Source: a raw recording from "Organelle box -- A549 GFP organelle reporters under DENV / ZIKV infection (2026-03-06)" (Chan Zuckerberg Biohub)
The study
Live A549 human lung adenocarcinoma cells, each well carrying one GFP-tagged organelle marker (MAP4, TOMM70, VPS35, ATG101, ATP1B3 or PEX3), were imaged in 3D every 6 h on a spinning-disk confocal in two uninfected wells, a Dengue-virus well and a Zika-virus well.

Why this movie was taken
It is one of 18 uninfected control fields for ATP1B3 (wells A5 and B5; this is B5), for comparison with nine Dengue and nine Zika fields. No virus was added here. Left panel: GFP-tagged ATP1B3, a plasma membrane marker, as a maximum projection that may not span the cells' whole depth, shown in grey with gamma 0.7; the brightest parts can saturate. Right panel: label-free phase reconstructed from brightfield, one plane, same field. Scale 0.353 µm per pixel. There are only four frames, at 0, 6, 12 and 18 h after the first, so cells can move, divide or detach unseen between them. Filming began a few hours after virus was added to the infected wells. Bleaching, drift and focus are uncorrected. Fields of one well may overlap and are not independent replicates. The field was not chosen for any event.

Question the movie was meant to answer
Without virus, what do the ATP1B3 signal, cell shape and cell coverage look like over 18 h, and do they change?

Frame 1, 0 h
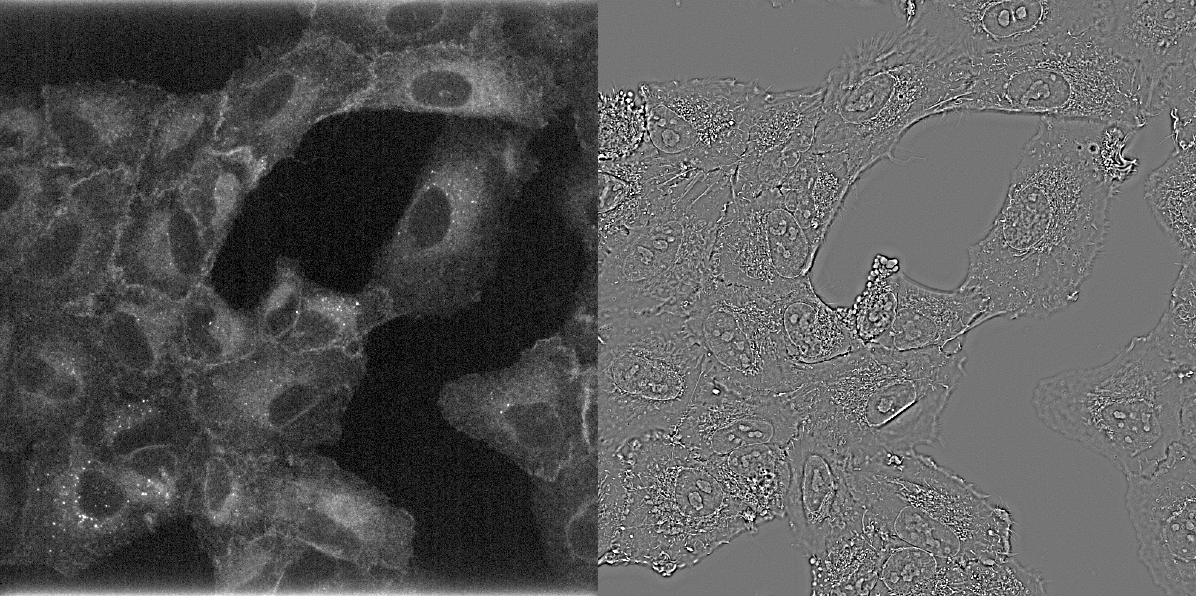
These A549 cells, a lung adenocarcinoma line, are growing as a flat, incomplete epithelial sheet. ATP1B3 is the β3 subunit of the Na⁺/K⁺-ATPase. From other work, β subunits pair with the catalytic α subunit in the ER and help it fold and reach the surface, where the pump exports three Na⁺ and imports two K⁺ per ATP, sustaining ion gradients and cell volume. Dengue and Zika remodel ER membranes, so this uninfected field shows how much the marker, cell shape and coverage vary without virus.

At this first time point most cells look healthy: they are well spread, with oval nuclei and clear nucleoli in phase. ATP1B3 traces thin, ruffled lines where neighbours meet, as two membranes lie side by side there. It also fills the cell bodies as a haze and excludes most nuclei. The haze probably combines upper and lower membrane with protein still in the ER, consistent with faint rims around some nuclei. A few cells carry bright puncta, probably endosomes, lysosomes or Golgi-derived carriers; their identity is untested.

Cells enclose much of an open gap, some along smooth, concave edges that suggest tension. One compact, granular cell at its lower margin may be stressed or dying. Open substrate leaves room for spreading and division.

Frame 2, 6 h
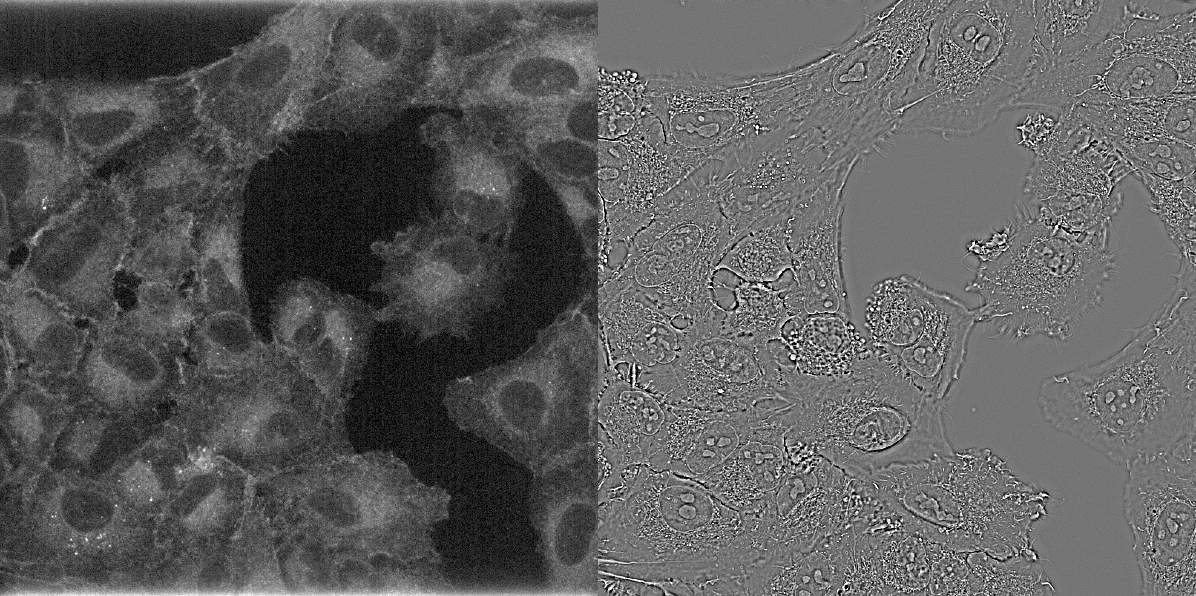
The sheet keeps remodelling without virus, as its cells spread, crawl and probably divide; bare substrate falls from roughly a quarter of the field to about 19%. Two smaller cells now occupy the place of the single large cell that flanked the gap. They are probably its daughters, re-spreading with spiky, ruffled edges, but mitosis fell between frames and migration could also explain them. At the lower margin, a ruffled cell has pushed its lamella about 14 µm farther onto bare substrate, probably through actin-driven protrusion. Cells have also covered the bare patch at the lower left and much of the space at the upper right.

The compact cell I suspected was dying appears to have survived: it and its neighbour remain together, with clear nuclei and a broader, thin margin. Inside the sheet, small ATP1B3-free spaces have opened between cells. The clearest two flank a pinched contact between two compact, granular cells without distinct nucleoli, so this may be a second pair caught just after division, having pulled away from its neighbours as it rounded. Ordinary rearrangement could instead have opened these and the other slits.

ATP1B3 still marks contacts and excludes most nuclei. The lower-left cells show fewer bright puncta, perhaps through trafficking, though focus or bleaching could contribute.

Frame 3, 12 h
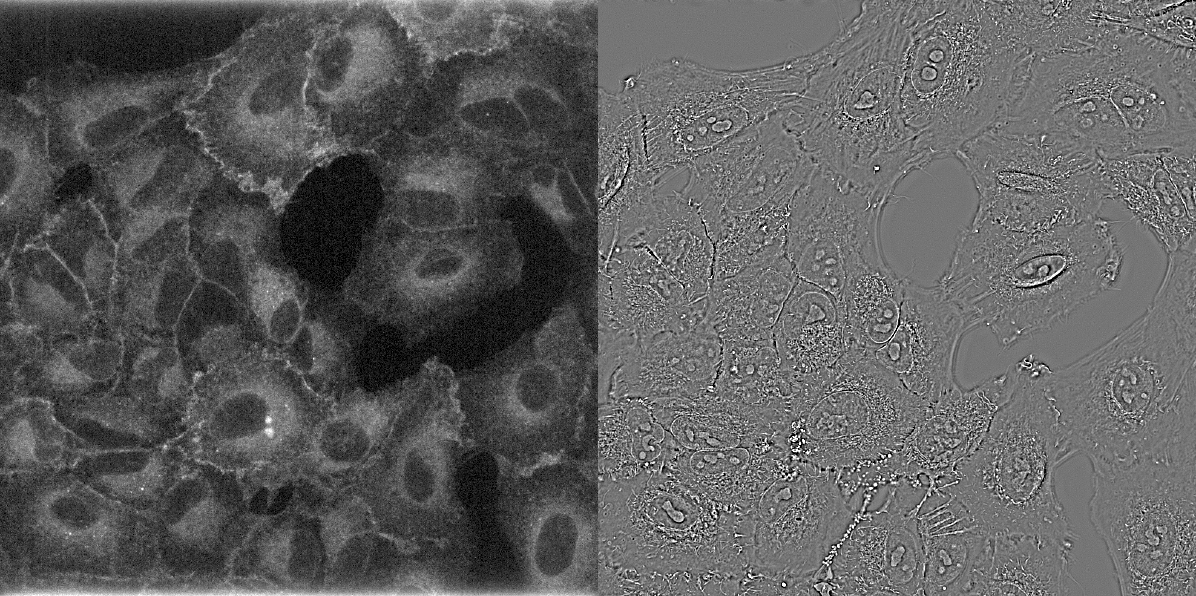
The sheet is closing its gap from several sides, mainly by cells spreading, and bare substrate has halved to about 10% of the field, the largest fall so far. The two probable daughters have flattened, lost their spiky margins and formed a thin, nearly straight ATP1B3 line between them. That contact fits sister cells but does not prove division. A thin lamella beside the formerly compact pair, faint in ATP1B3, now reaches the daughters and seals off the upper pocket more broadly than the narrow bridge there before. At the lower margin, ruffled cells have met the cell across the gap, so the long lower opening is now split into a crescent and a separate pocket, probably by actin-driven crawling followed by adhesion.

Most of the small spaces inside the sheet at 6 h have closed, including those around the compact granular pair, and others have appeared elsewhere. They are therefore transient, whether made by division or by rearrangement. Several neighbours on the left now share sharper, more continuous ATP1B3 borders, probably from tighter membrane apposition, though focus could contribute. Ruffled, brighter edges on some cells suggest folded or overlapping membrane. One cell has large bright puncta beside its nucleus, possibly endolysosomes, showing that such structures can arise without virus.

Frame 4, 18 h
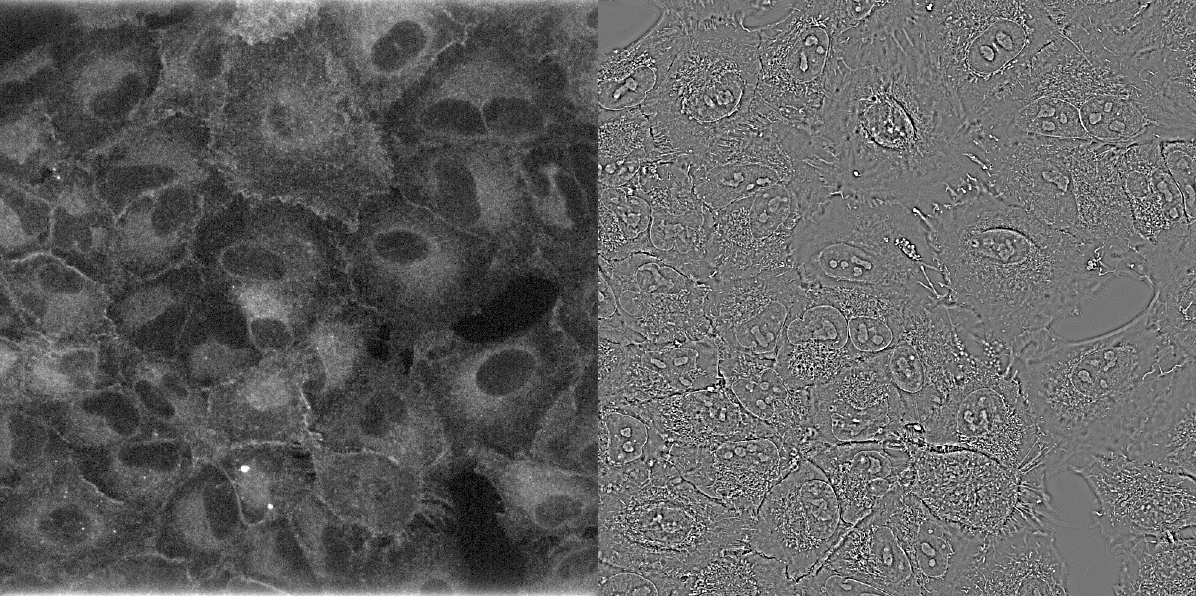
The sheet has almost closed its gap without virus: cells have spread across the upper pocket and most of the crescent beside it, leaving one oval opening, another pocket below and a few small slits. Cells also cover most of the bare substrate at the upper left, so only about 2 to 3% of the field stays bare. Lamellar crawling and spreading probably did much of this. A very broad cell above the closed pocket has a ruffled ATP1B3 edge, suggesting that its margin meets or overlaps its neighbours.

Division probably continues too. Beside the lower pocket, a compact, granular cell has lost any clear nuclear outline or nucleoli, and ATP1B3 haze crosses its centre around only small, irregular darker patches. ATP1B3-positive spikes radiate from its edge. This fits a cell rounding into mitosis: in other cells, adhesions shrink at mitotic entry and the withdrawing margin leaves retraction fibres (PMC9106588). No DNA marker confirms it, and retraction for another reason remains possible.

ATP1B3 still marks contacts, cytoplasmic haze and rims around nuclei, but some left-hand borders are less sharp than at 12 h, so that sharpening was not lasting maturation. Bright puncta appear in a smaller lower cell, which need not be the cell that carried them at 12 h. Over 18 h, coverage rose and shapes changed without an obvious shift in the marker's overall distribution.

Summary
These uninfected A549 cells behaved as a loose, motile epithelial sheet that filled bare substrate by spreading, crawling and probably dividing. ATP1B3, which pairs with the Na⁺/K⁺-ATPase α subunit, marked their contacts and ruffled edges. It also gave a cell-body haze that probably combines surface membrane with ER protein.

At 0 h, well-spread cells bordered a large gap, already divided by one large cell. By 6 h, two smaller cells, probably daughters, stood in that cell's place; small spaces had opened inside the sheet, some around a compact pair that may also have just divided. By 12 h, the probable daughters had flattened and shared a thin ATP1B3 contact, most earlier spaces had closed, and bridging cells had split the lower opening. By 18 h, cells had covered the upper pocket and much of the remaining crescent, leaving two main openings, and a compact cell with radiating spikes was probably rounding into mitosis.

Protrusion and adhesion probably drove closure, with division adding cells: visible nuclei rose from about 25 to nearly 40 by eye, though some cells may have crawled in. The six-hour interval hides the motions, most mitoses and the fate of individual cells.

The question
The movie answers this partly. Without virus, coverage rose throughout: bare substrate fell from about 25% of the field to 19, 10 and 2.5%, fastest between 6 and 12 h. Cells stayed mostly flat, with clear nuclei, but individual outlines changed substantially between frames. ATP1B3 kept the same broad distribution in all four frames: contacts, haze, some perinuclear rims and scattered puncta. Border sharpness varied, with crisp left-hand contacts at 12 h but softer ones at 18 h, so such variation need not indicate infection. The typical cell-area signal rose about 15% by 6 h and then stayed nearly level, but this small change cannot be assigned to biology because focus and bleaching are uncorrected, and other fields also rise in the first interval. Two other control fields, one from each well, filled in too (bare area 32 to 7% and 26 to 9%). Three fields still cannot define normal variability or a viral effect; the full control and infected sets are needed.

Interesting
1. Smooth, concave gap margins (0–12 h) coexist with ruffled ones. In other epithelia, crawling favours convex edges and purse-string movement concave ones (PMC12527913), so both may operate here; moderately unsure. Image F-actin and myosin II every few minutes, then inhibit myosin or Arp2/3 separately.

2. Two cells at 18 h largely lose ATP1B3 exclusion from the nuclear area. The compact, spiky one is probably mitotic (moderate confidence). The very broad one keeps a nuclear outline in phase, so overlap with neighbours, early prophase or the projection's limited depth could explain it (low confidence). Nuclear exclusion might thus report division, which a virus comparison must not mistake for infection. Test with a DNA dye, full-depth stacks and mosaic membrane labels.

3. A few cells carry bright puncta, including large juxtanuclear ones at 12 h and bright spots in a lower cell at 18 h. These may be endolysosomes turning over the pump, or aggregates of tagged protein. The heterogeneity is clear, its cause uncertain. Test with LAMP1 and Golgi co-labelling, surface pulse-chase, and antibody staining of untagged cells.

